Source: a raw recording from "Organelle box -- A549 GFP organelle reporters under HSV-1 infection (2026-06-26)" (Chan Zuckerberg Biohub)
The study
Live A549 human lung adenocarcinoma cells, each well carrying one GFP-tagged organelle marker (NPM1, H2BC21, SLC3A2, ACTB, G3BP1 or CLTA), are left uninfected or infected with mCherry-tagged herpes simplex virus 1 (HSV-1) at MOI 3 and imaged on a spinning-disk confocal.

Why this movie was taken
It is one of 32 infected fields with this marker (wells B4, C4; this one is B4), alongside 9 uninfected fields (well A4). It was not chosen for what it shows. Top left: GFP-tagged ACTB, a marker for the actin cytoskeleton, as a maximum projection that may not span the cells' whole depth. Top right: label-free phase, one plane. Bottom left: the virus's mCherry, which fills infected cells, one plane. Bottom right: Hoechst (DNA), one plane. Seven frames, at 0, 3, 6, 9, 12, 15 and 18 h after virus was added; 0.352 µm per pixel. Cells can move, divide or detach unseen between frames. Fluorescence is shown at gamma 0.7 with fixed contrast, and the brightest parts can saturate. Bleaching, drift and focus are uncorrected. Fields of one well may overlap and are not independent replicates.

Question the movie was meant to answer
What, if anything, happens to the GFP-ACTB signal, cell shape, nuclei and viral mCherry over 18 h after virus is added, and how does this compare with uninfected fields?

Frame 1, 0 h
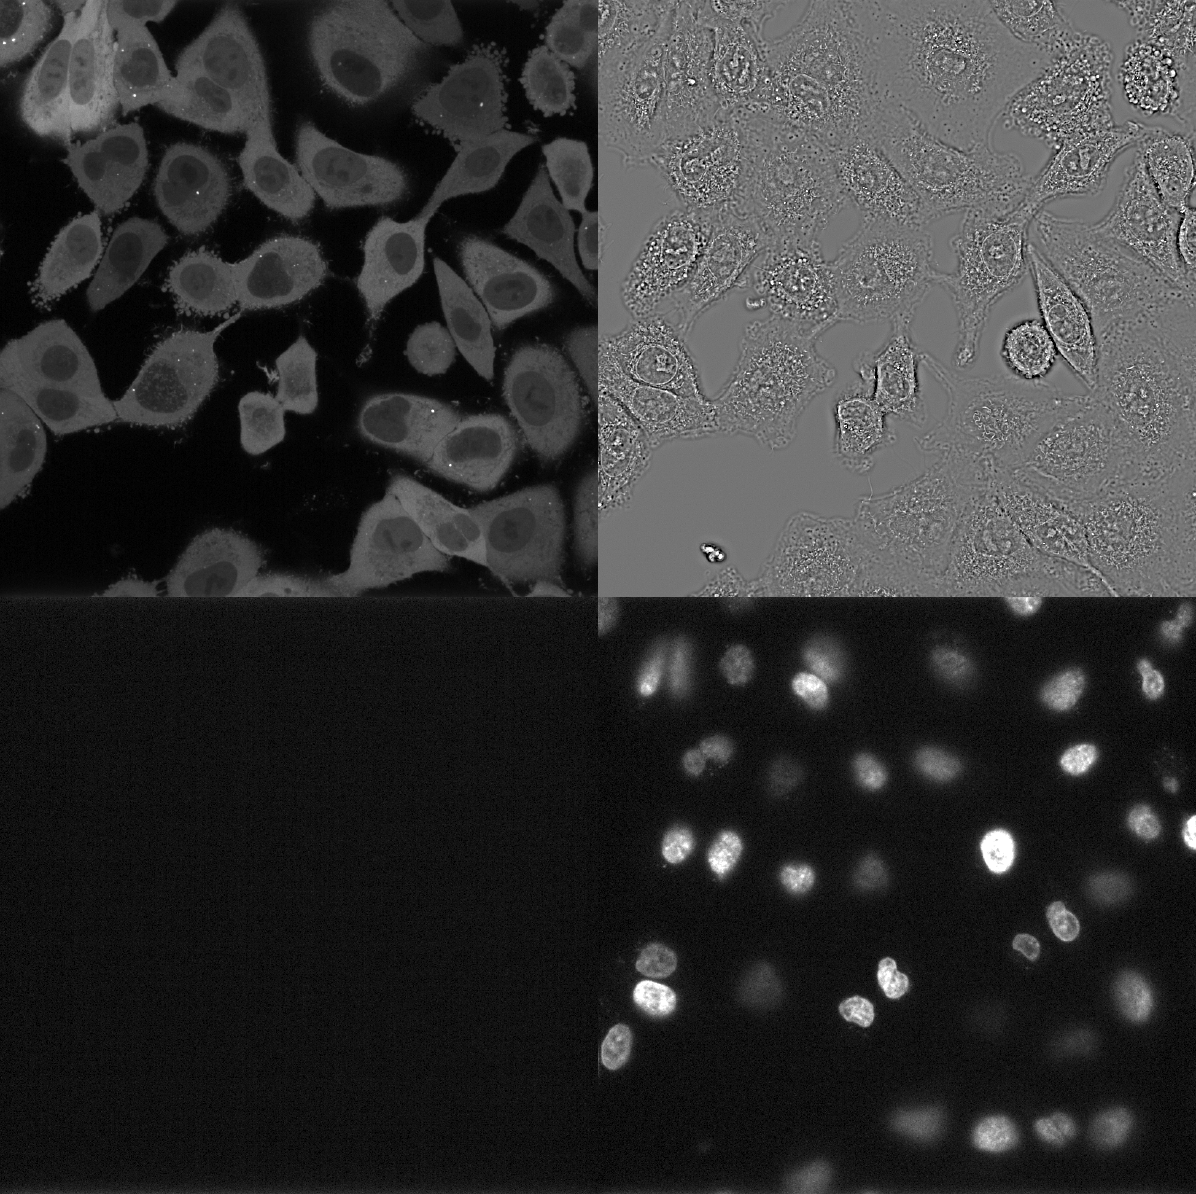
These A549 lung carcinoma cells shape themselves and hold the substrate with actin, which cycles between soluble monomers and filaments in the cortex, protrusions and stress fibres. GFP-ACTB reports where tagged actin sits, but diffuse signal cannot by itself separate monomer from fine filaments. HSV-1 is known to enter by membrane fusion, travel along microtubules to the nucleus and release its DNA there. Viral transcription, genome replication and capsid assembly then reorganise that nucleus, often while the cell rounds. The experiment asks whether actin and cell shape change as infection proceeds.

At 0 h the cells look to be in their pre-expression state: mCherry is at background, as expected before viral genes can make detectable protein, so it cannot tell which cells have taken up virus. Most cells are spread, with thin lamellae in phase reaching beyond the obvious GFP. GFP-ACTB is mostly diffuse in the cytoplasm and lower in nuclei, consistent with active actin export; stress fibres are not evident, perhaps because the projection misses the basal layer. Some cells carry beaded, bleb-like margins, and one is rounded with a small interphase-like nucleus, so neither feature later proves infection. Hoechst shows mainly oval interphase nuclei with textured chromatin; dim, blurred ones probably lie out of focus.

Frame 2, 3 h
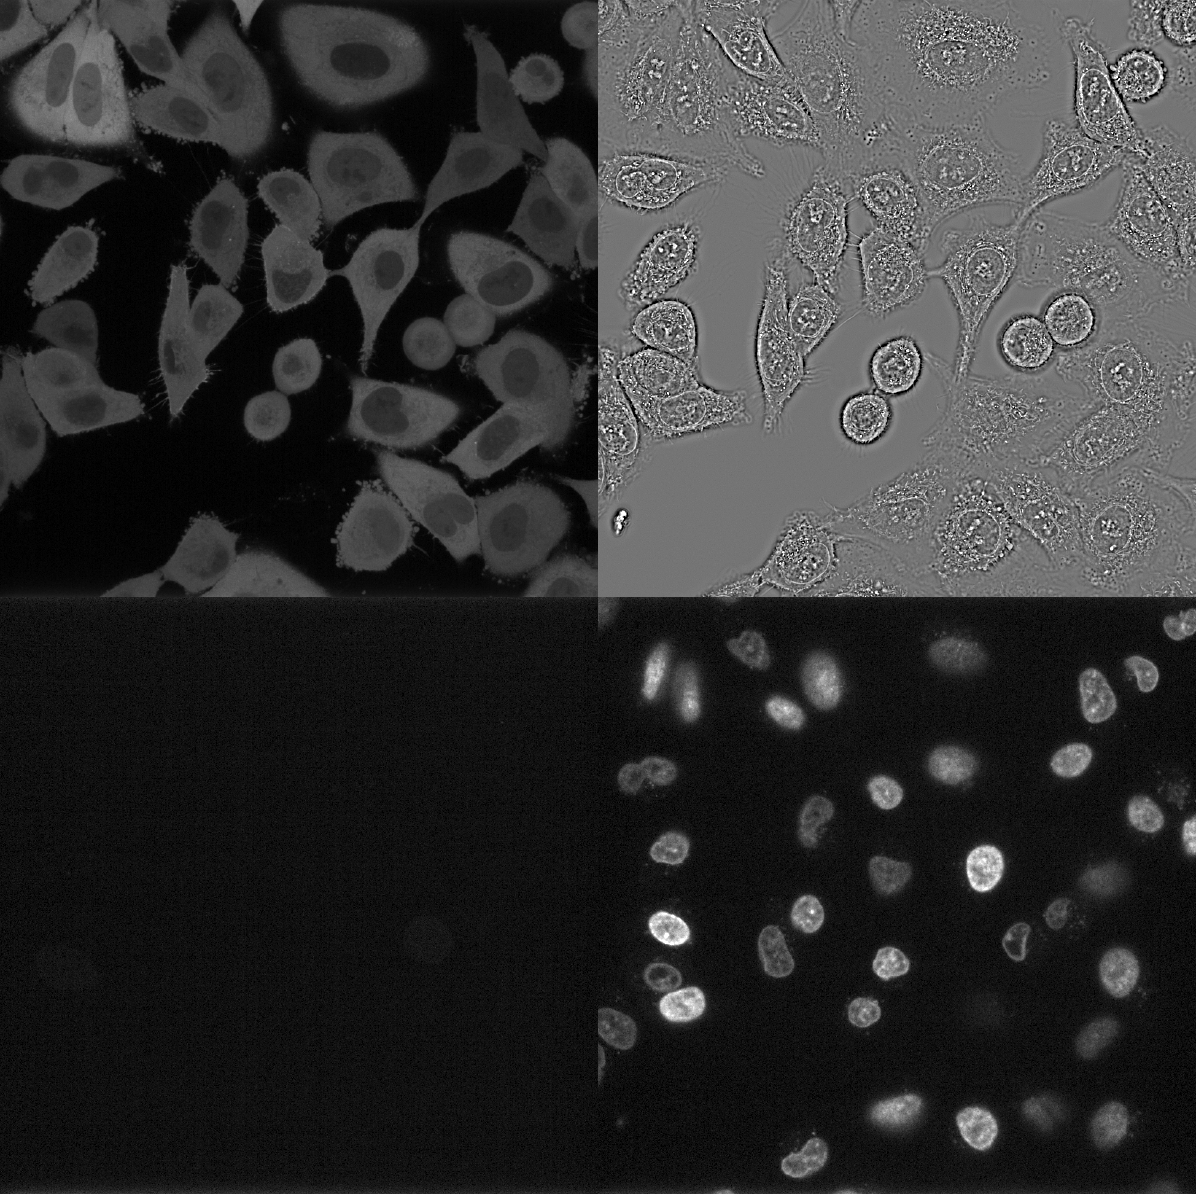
Viral gene expression has probably begun in at least two cells, while many others retract. Barely detectable mCherry appears in a cell at the left of the field and in the cell already round at 0 h. Both have hollow-looking nuclei, with Hoechst concentrated at the rim. In other HSV-1 infections, growing replication compartments push host chromatin outward; that may be starting here, although sharper focus also exposes nuclear rims.

Three cells beside the open space or next to that round cell have lost their angular or spindle shapes and rounded, yet show no clear mCherry. Elsewhere, cells narrow and bristle with thin GFP-ACTB-positive projections, probably retraction fibres or filopodia, as gaps open. Three uninfected fields instead stay flat and spread further over these 3 h, so stress from imaging alone is unlikely; early infection below mCherry detection, or contact with the inoculum, could drive contraction and weaken adhesion. GFP-ACTB stays mainly diffuse and low in most nuclei, so cells have changed shape without obvious bulk actin redistribution.

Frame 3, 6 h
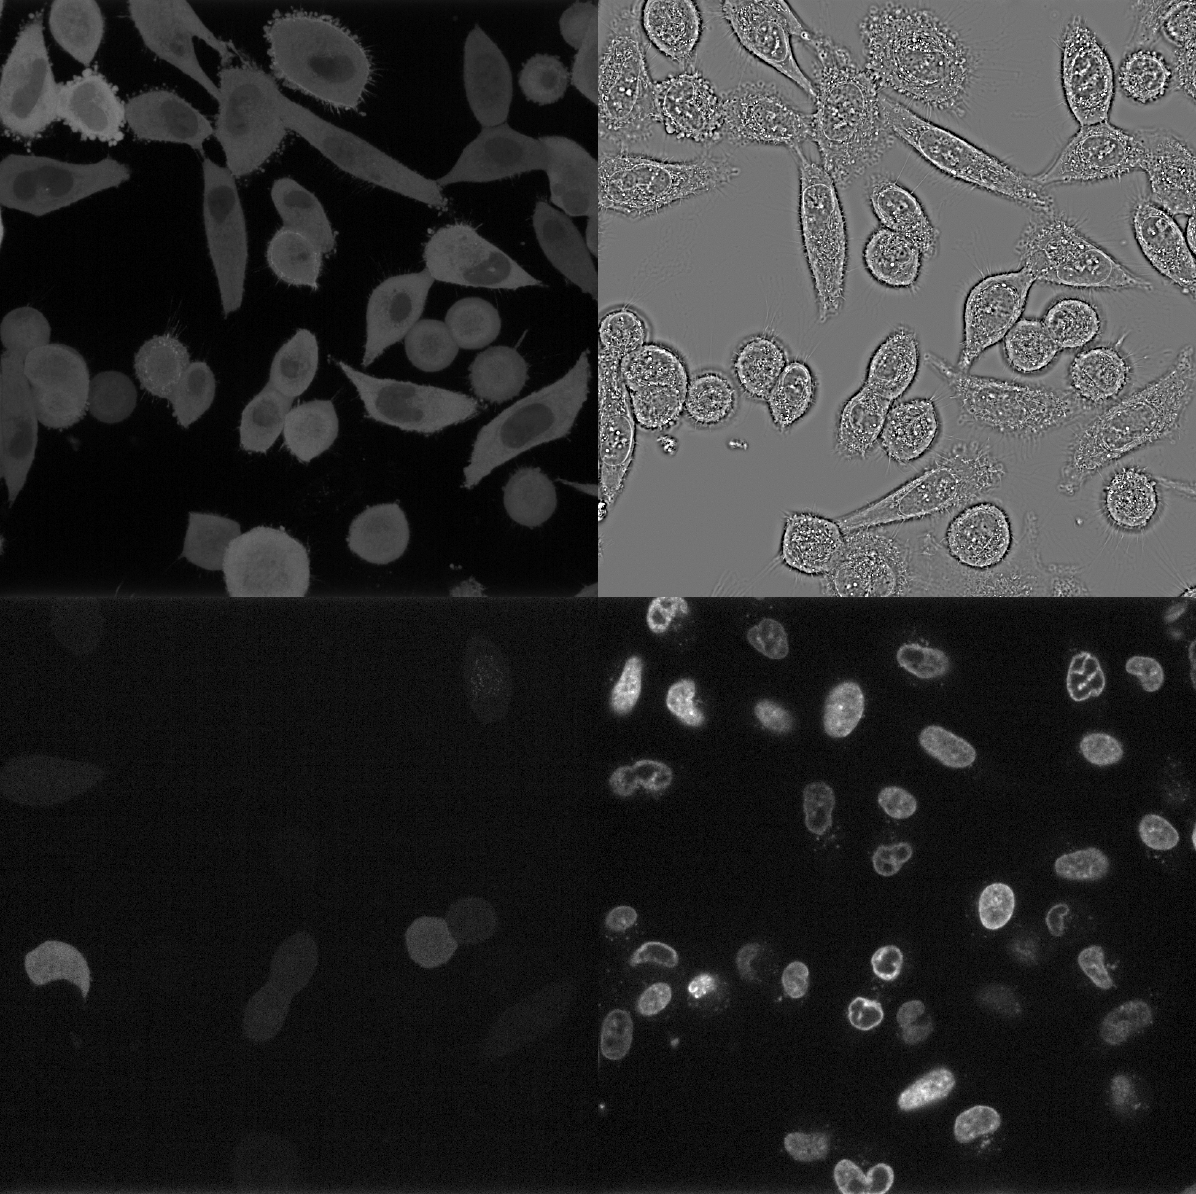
Infection has moved from early expression into nuclear takeover in several cells, and retraction is at its fastest. mCherry has strengthened in the left-hand cell and in the first round cell, and has appeared faintly in about eight more. All three cells that rounded by 3 h without clear mCherry are now positive, so their rounding probably included early infection below detection. Two of these, beside the open space, have since become oval, so rounding is partly reversible.

Their nuclei were textured at 3 h and now have Hoechst-poor centres and sharp rims; the upper-right spindle cell's nucleus is split into dark compartments by chromatin strands, and fine mCherry puncta lie within that nuclear outline. Growing viral replication compartments pushing host chromatin aside would explain the hollowing; in Vero cells they coalesce around 4 h [PMC6832731]. Some nuclei look hollow without clear mCherry, so reporter and nuclear change need not be synchronous.

The cells' GFP footprint shrinks from about 56% to 42% of the field, while uninfected fields keep spreading. GFP-ACTB stays diffuse, but nuclei stand out less against the cytoplasm, probably because rounded cells stack cytoplasm over them in projection. One round, mCherry-negative cell has clumped chromatin, possibly dying or mitotic.

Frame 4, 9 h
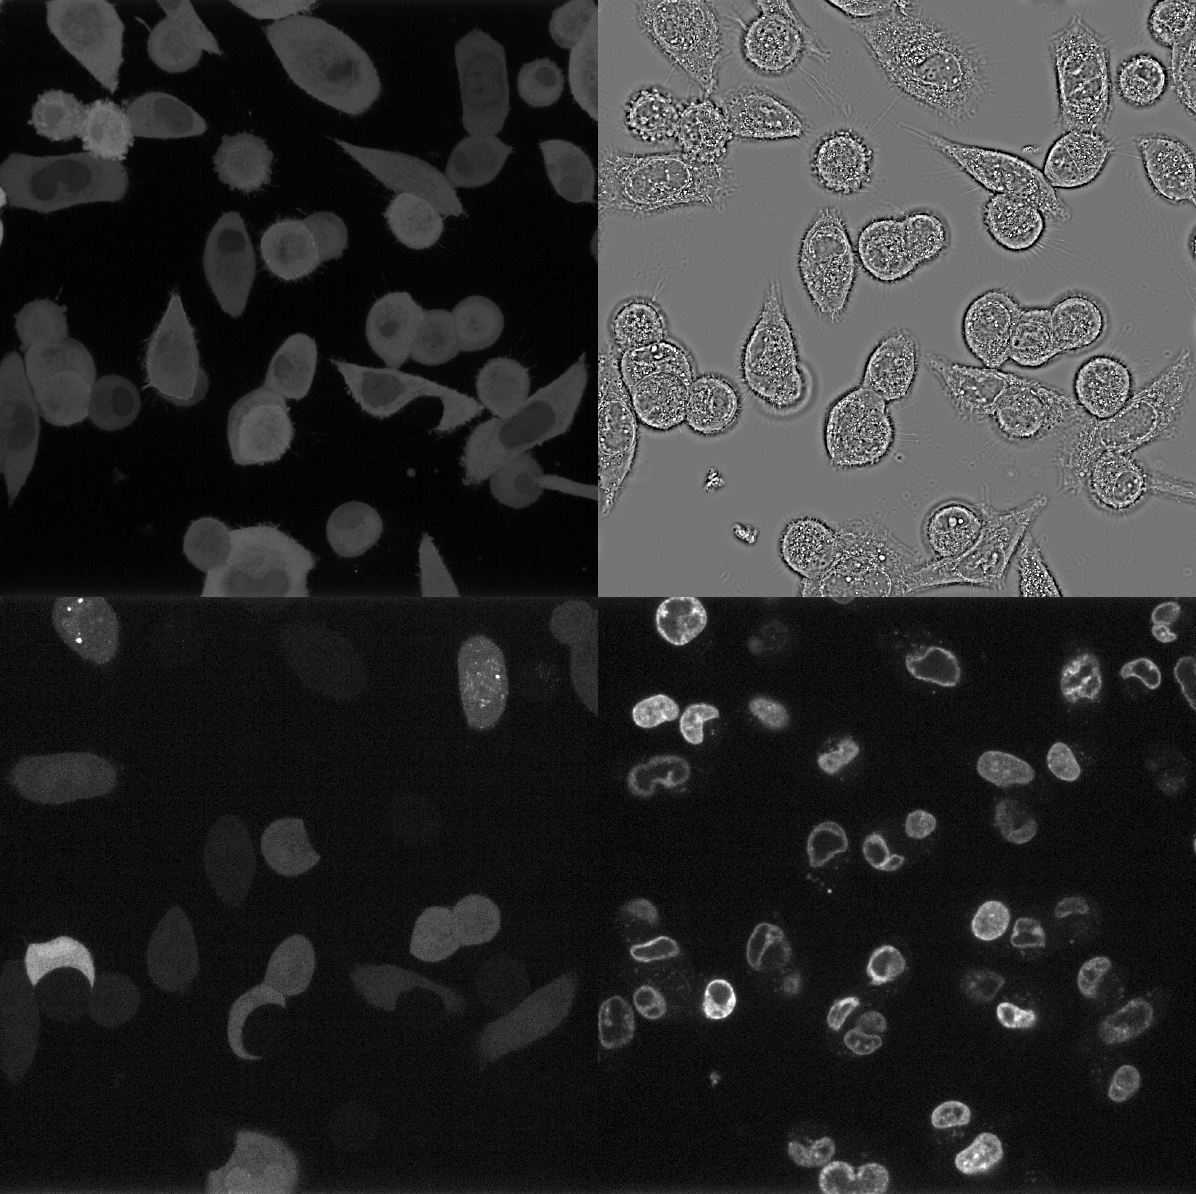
Infection is now spreading through its expression and replication phases, but cells remain out of step. mCherry is detectable in roughly 25 of about 40 cells, several only just above background, with the left-hand cell still the brightest. The upper-right spindle's puncta brighten and a cell at upper left now has them too; most lie within the Hoechst outline, so nuclear reporter accumulations are as plausible as trapped vesicles.

Nuclear takeover has advanced: the large upper cell's nucleus, partly hollow at 6 h, is now a thin Hoechst rim around an almost empty centre while its mCherry is only faint, consistent with merging replication compartments. The round cell with clumped chromatin at 6 h now has a hollow interphase nucleus and faint mCherry, so infection explains it better than mitosis or death.

The broad central cell has rounded and become spiky without clear mCherry, whereas a formerly round, now mCherry-positive cell has become teardrop-shaped. Cell shape therefore tracks infection stage poorly. Crescent-shaped mCherry marks infected cells indented or overlain by dimmer neighbours. GFP-ACTB remains mostly diffuse, and its nuclear shadow stays weak in many rounded cells, which the projection could produce without actin entering nuclei.

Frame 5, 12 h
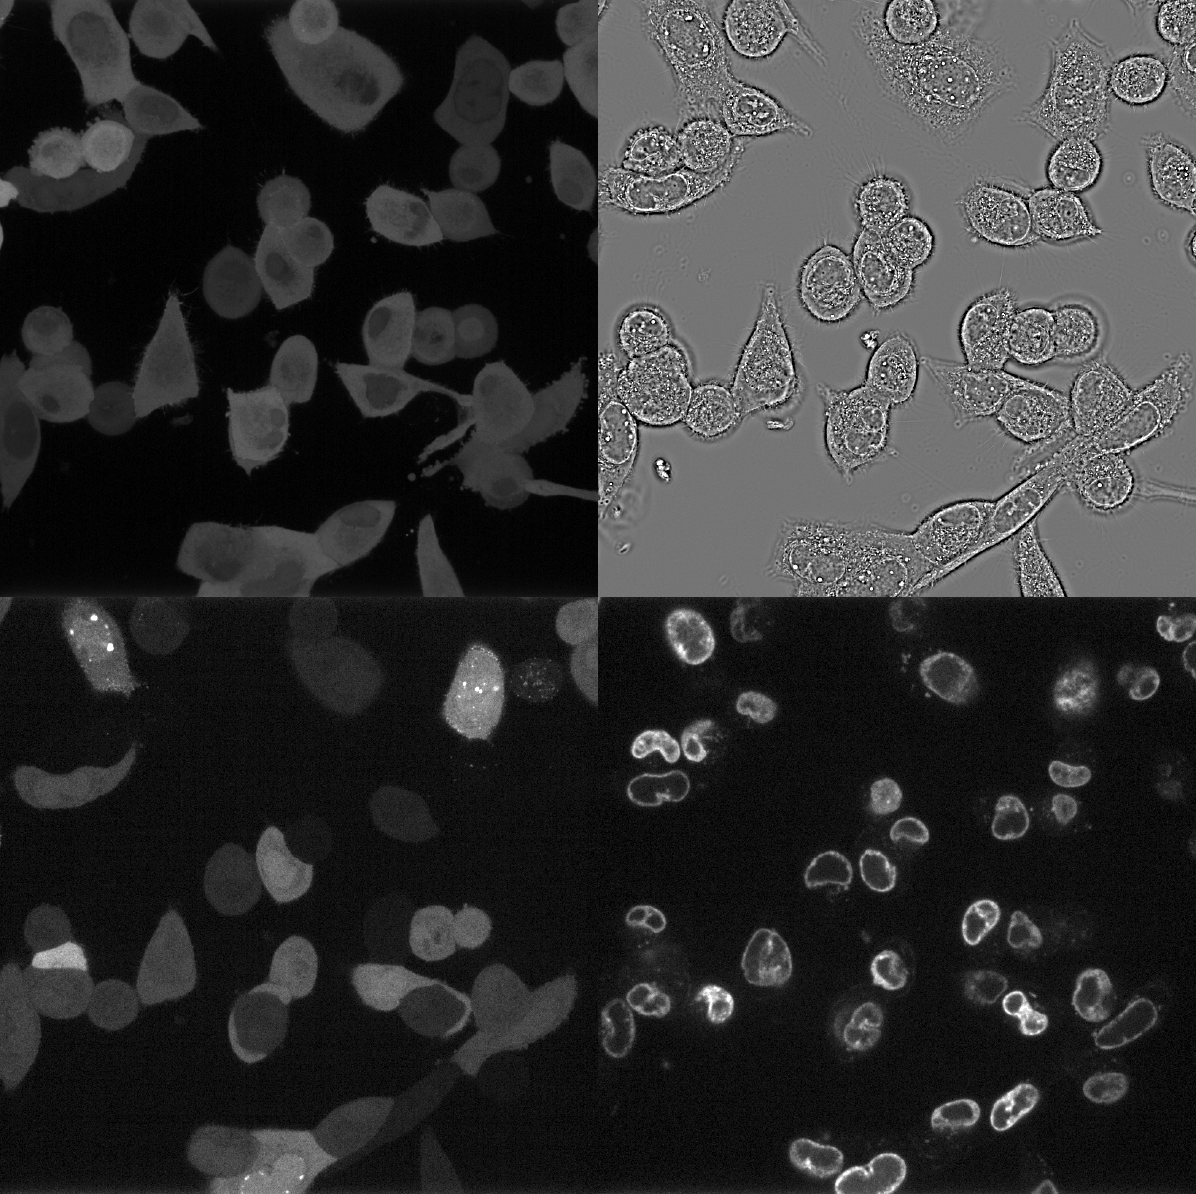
Viral gene expression has now reached most cells, with mCherry detectable in roughly 33 of 41, and late infection does not lock them into a rounded form. The upper-right cell brightens and its puncta become fewer and more discrete. Its round neighbour has puncta with very little diffuse mCherry, which argues against aggregation from abundant reporter alone. Uninfected fields show almost no such puncta, so ordinary autofluorescence is unlikely; vesicle-trapped, taken-up or nuclear reporter remain possible.

Nuclear takeover continues: in the right-hand spindle cell and the left-hand spread cell, chromatin has thinned to a rim around a nearly empty centre, probably as replication compartments merge. The two spiky upper-left cells have compartmented nuclei but still lack clear mCherry, so a negative cell need not be uninfected.

Several round cells have respread or become angular, especially along the bottom, and others press into clusters. One bright cell wraps a thin arm around an infected neighbour that has no detectable GFP-ACTB. They evidently retain working adhesion and actin. GFP-ACTB stays mostly diffuse; some flat cells keep dark nuclei, but many rounded or overlapped cells do not. Beaded, bleb-like margins appear on the lower-right cells.

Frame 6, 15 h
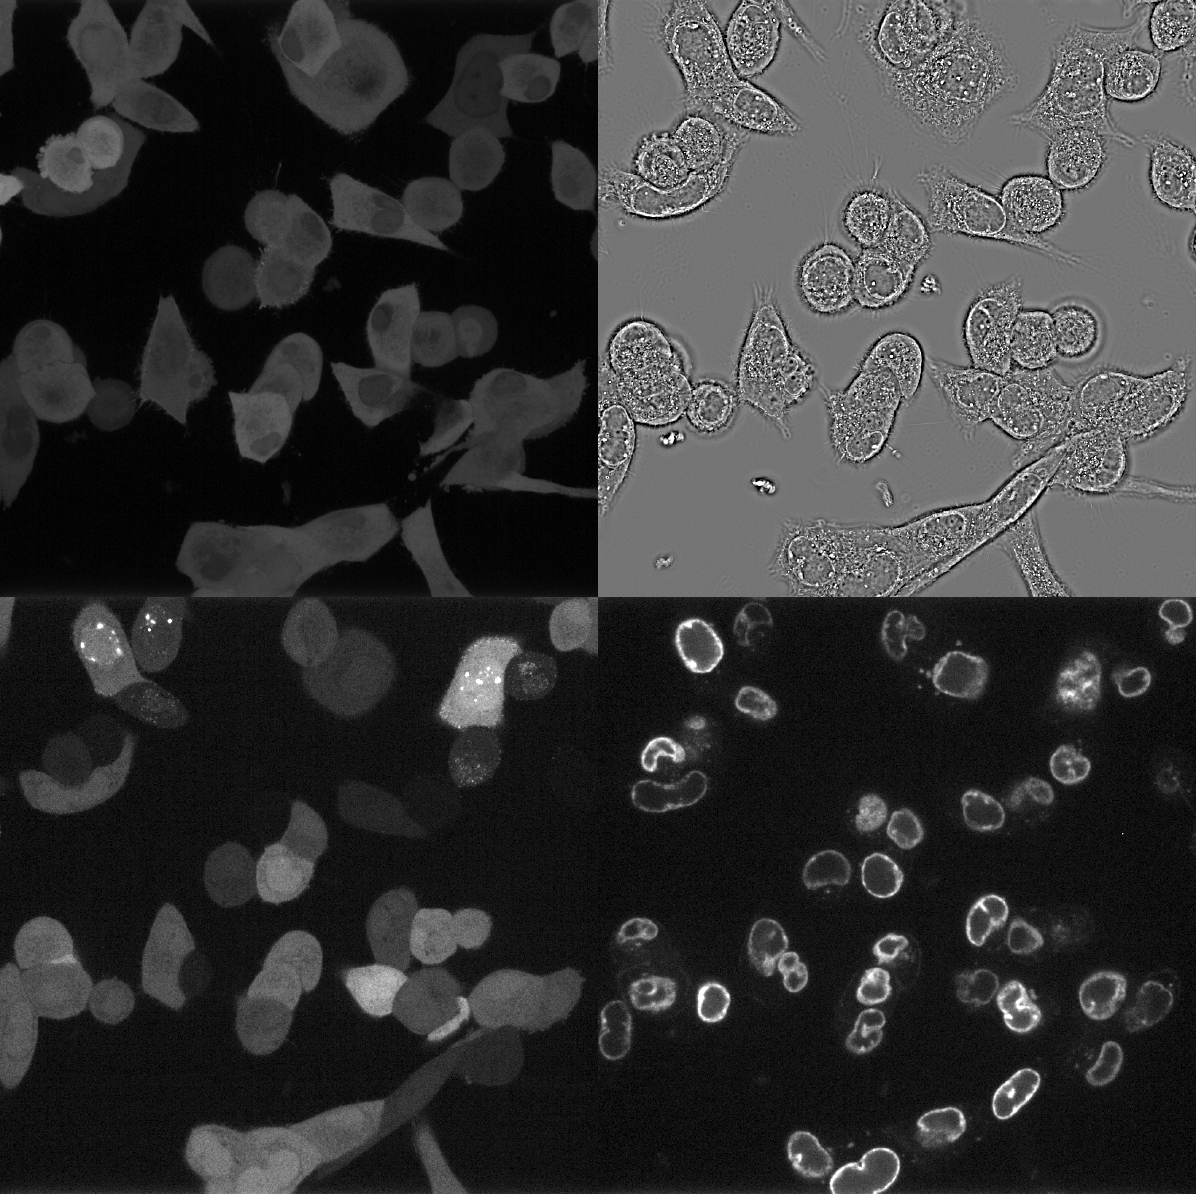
Infection is now near-saturating the field, although cells still differ widely in reporter and nuclear stage: roughly 40 carry mCherry, and both spiky upper-left cells are now faintly positive, so their compartmented nuclei did precede clearly detectable reporter.

Chromatin is still being displaced, probably as replication compartments merge: the upper-left cell's nucleus, fuller-looking at 12 h, is now a sharp rim around a Hoechst-poor centre. The brightest upper-right cell's chromatin looks blotchy, but its nucleus was already divided into compartments at 6 h and is blurrier now, so this probably reflects the optical plane rather than slow takeover.

Puncta become prominent in three more cells, each touching one of the two bright, punctate cells. Two of them had only faint traces at 12 h, and a cell at the bottom edge already had puncta without touching either, so contact with a punctate cell is not required.

Adhesion stays dynamic: the round cell on the large upper cell has become angular, while a pointed central cell has rounded. The thin arm noted at 12 h now ends as an isolated strip, perhaps a severed or out-of-plane process, or a separate cell. GFP-ACTB remains diffuse.

